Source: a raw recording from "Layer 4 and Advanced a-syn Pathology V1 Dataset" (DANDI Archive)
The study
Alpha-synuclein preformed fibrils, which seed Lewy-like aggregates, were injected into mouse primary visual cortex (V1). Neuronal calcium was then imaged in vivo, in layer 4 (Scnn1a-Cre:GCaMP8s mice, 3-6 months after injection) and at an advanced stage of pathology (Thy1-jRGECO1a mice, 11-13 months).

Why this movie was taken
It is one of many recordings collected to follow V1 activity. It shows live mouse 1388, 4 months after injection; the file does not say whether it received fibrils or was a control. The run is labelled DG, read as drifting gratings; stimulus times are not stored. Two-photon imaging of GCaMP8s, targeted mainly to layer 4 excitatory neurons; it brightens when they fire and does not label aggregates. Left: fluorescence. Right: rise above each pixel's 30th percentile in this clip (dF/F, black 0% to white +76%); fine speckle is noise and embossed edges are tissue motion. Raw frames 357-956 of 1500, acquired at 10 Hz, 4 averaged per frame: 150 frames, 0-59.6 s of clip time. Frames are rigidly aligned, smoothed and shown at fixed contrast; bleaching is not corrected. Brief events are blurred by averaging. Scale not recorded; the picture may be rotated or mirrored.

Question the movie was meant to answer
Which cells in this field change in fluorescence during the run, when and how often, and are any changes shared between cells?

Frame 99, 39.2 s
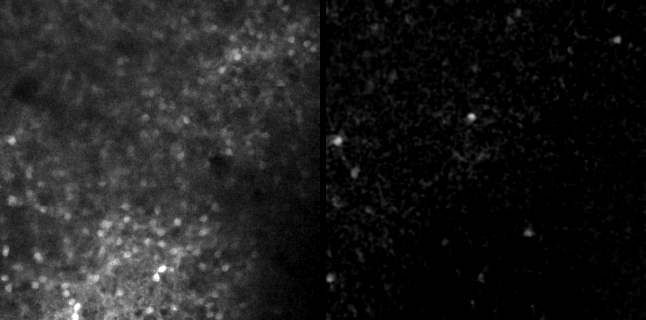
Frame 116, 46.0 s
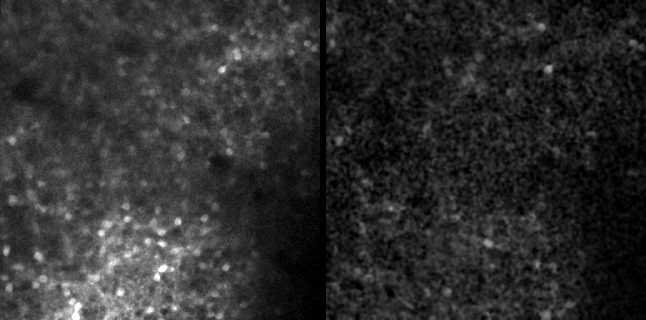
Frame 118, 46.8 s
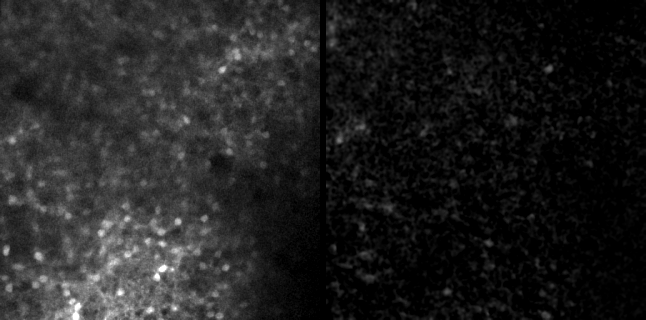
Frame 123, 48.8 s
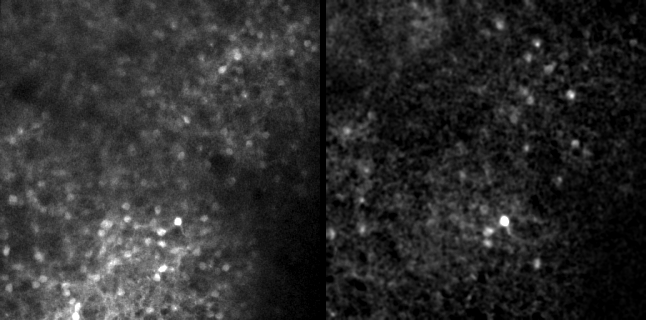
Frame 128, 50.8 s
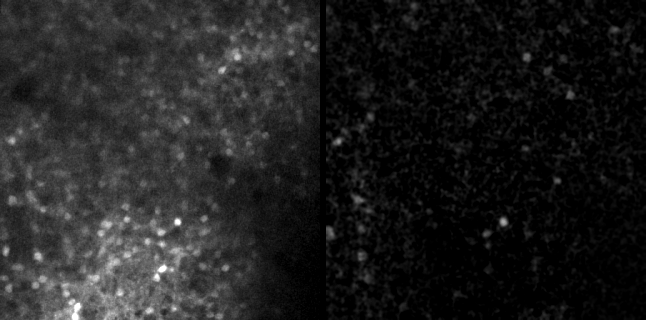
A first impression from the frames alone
Each off-beat rise is followed about 2 s later by a weak or missing beat. In the notes' timing the diffuse signal beats about every 4 s, with clear off-beat rises at 32.8, 40.4 and 52.0-52.4 s. The on-beat rises due about 2 s after each are the weak ones at 34.8 and 42.4 s, and the one due near 54 s is absent (field near black at 54.4 and 56.0 s). The notes list these as separate irregularities, but the pairing suggests that an off-beat event suppresses the next response. Guesses: synaptic depression or recurrent inhibition after spontaneous or arousal-driven activation, a change of state, or stimulus offsets and blank trials. With only three cases this could be chance, and motion streaks blur 34-35.6 s and part of 41.6-42.4 s. The local rise at 28.8 s was followed by a strong beat, so any suppression would need a broad or strong off-beat event; the 40.4 s rise was itself mainly in the dense patch.

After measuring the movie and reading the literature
Weak visual beats after extra activity: probably coincidence
In one minute of mouse visual cortex activity that pulses about every four seconds, three of eight extra rises come before small pulses while five come before normal or strong ones, and no clear rule appears in four other recordings, so coincidence is likelier than suppression, though a weak effect cannot be excluded.

First, what could not be tested. Stimulus times and order, pupil and running are not stored, and only 600 of 1,500 raw frames are in this clip. No cause of a weak response can therefore be shown.

What is seen: activity in this field pulses every 3.94 s, in diffuse signal and in cell bodies. A pulse near this period exceeds a noise model in three of five grating runs and is borderline in two (p=0.047, 0.06); it is absent in the one spontaneous run. It is probably the response to successive gratings. It scales with local brightness, so it is indicator signal and not stray light.

The first reader proposed that each extra, off-beat rise suppresses the next pulse. The count is three of eight: off-beat peaks at 32.8, 40.4 and 52.0 s precede weak pulses, but those at 0.8, 8.0, 15.6, 28.8 and 48.8 s precede normal or strong ones. The 48.8 s rise is taller than the three named, and the next pulse is the tallest after 20 s. One more weak pulse, at 57.2 s, has no off-beat peak before it.

The three named peaks are nevertheless the most prominent, and this main clip alone is nominally unusual (p=0.018-0.073 against surrogates). Removing linear trend over the clip does not abolish it (-0.58 for rise, p=0.015), and dropping any one case leaves rho=-0.40. These count against a pure-chance reading. On the other side, the test was chosen after the pattern was seen, two of the three cases overlap frame motion, and without those cycles rho=-0.30, p=0.32. Coarser time bins shrink the 32.8 and 40.4 s peaks to 2.7 and -0.1% in one alignment, so they depend on one or two averaged frames.

Across five grating movies, average off-beat activity does not predict the next pulse (74 cycles, rho=0.03). Pooled prominence tests against surrogates give p=0.58, 0.24 and 0.058; none of four other movies is significant. Pooled power for a strong (1.5 SD) effect is 88.5-95.5% by height or top-three, 37% by rise; single-movie power is only 18-58%. A strong general effect is unlikely; a weak or mouse-specific one is open.

Nearest known work is PMC9722264 (opened): in a slow-wave state, responses fail for about 2 s after a spontaneous wave. In PMC6510533 ongoing and evoked activity add. Nothing is left as demonstrably new. I judge the pairing a coincidence in a short excerpt (about 70%). The full run with stimulus times would settle it.

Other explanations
1. Brief suppression or refractoriness after a sharp population event (about 15%). For: three of three most prominent peaks; nominal main-clip p; a roughly 2 s refractory period after spontaneous slow waves is published. Against: 5 of 8 peaks not followed by a weak beat, including 48.8 s; 0 of 4 other movies; the spontaneous run, cut at an arbitrary 4 s phase, gives a similar top-three effect (-0.92 SD, p=0.047), so it may not concern stimulus responses at all. Cell increments in off-beat and next-beat frames correlate 0.34-0.65; a shared baseline inflates this, so it does not decide.
2. Stimulus order: weak beats are blank or weakly driving trials, off-beat rises are offset responses (about 10%). Could not be run: order not stored, and trial cell patterns are too weakly correlated (mostly -0.2 to 0.4) to identify repeats.
3. Movement or arousal (about 5%). For: two of three cases overlap frame motion. Against: overall r=0.04. No pupil or running data.
4. Light leak or display as the source of the beat: unlikely.

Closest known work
PMC9722264 (opened, passages) is nearest: in mouse sensory cortex during slow wave activity, sensory stimuli less than about 2 s after a spontaneous slow wave often fail to evoke a wave. Same: spontaneous event then weak response at a 2 s scale, calcium imaging. Differs: known stimulus times, slow-wave state (sedation), whole waves and not few-percent layer 4 signals. Nothing is established here as new beyond it.
PMC6510533 (opened, passages): ongoing and visual activity add in mouse cortex and explain much trial variance.
PMC7728401 (opened, passages): model of evoked plus spontaneous activity in mouse V1, assumed additive.
PMC3382731 (opened, passages): human V1 fMRI, largely linear addition.
PMC5519560 (opened, passages): grating responses and shared trial variation in mouse V1 layer 2/3 neuropil; no off-beat suppression in passages read.
PMC8643497 (opened, passages): fibril-seeded somatosensory cortex, more spontaneous activity and synchrony; no such pairing.
PMC3789212 (not opened; hit): contrast adaptation in mouse V1.

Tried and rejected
Could not be run: alignment to stimulus times, pupil and running covariates, all 1,500 raw frames (this clip holds 600, 40%).
Averaged off-beat level against next beat in the main clip: detrended -0.38, p=0.16; raw -0.09, p=0.75. In same-mouse rec_16239198 it is positive (0.45, p=0.09; raw 0.53, p=0.04). On-beat against following off-beat: no effect.
Prominence against rise: main -0.64 (p=0.01), pooled -0.40 (p=0.0006), four others -0.33 (p=0.011); these plain p values ignore the negative bias of the measure, and surrogate p values are 0.027, 0.058 and 0.21.
Only the reader's part (after 32 s, 7 beats): height -0.11, p=0.82; rise -0.50, p=0.25; too few to decide.
Residual autocorrelation at 2.0 s: 0.01 in the main clip, no dip. Rotating the assumed phase: nearby phases similar, opposite ones not. Dropping any one of the three cases leaves rho=-0.40. Trial matching: inconclusive. One script failed on syntax.
Processing: frame averaging (0.4 s), alignment and contrast cannot make a 4 s beat seen in grating runs, but averaging decides how tall one- or two-frame peaks look, and the excerpt (15 cycles) can produce a run of three by chance. The traces come from the left panel, so the right panel's baseline is not involved.

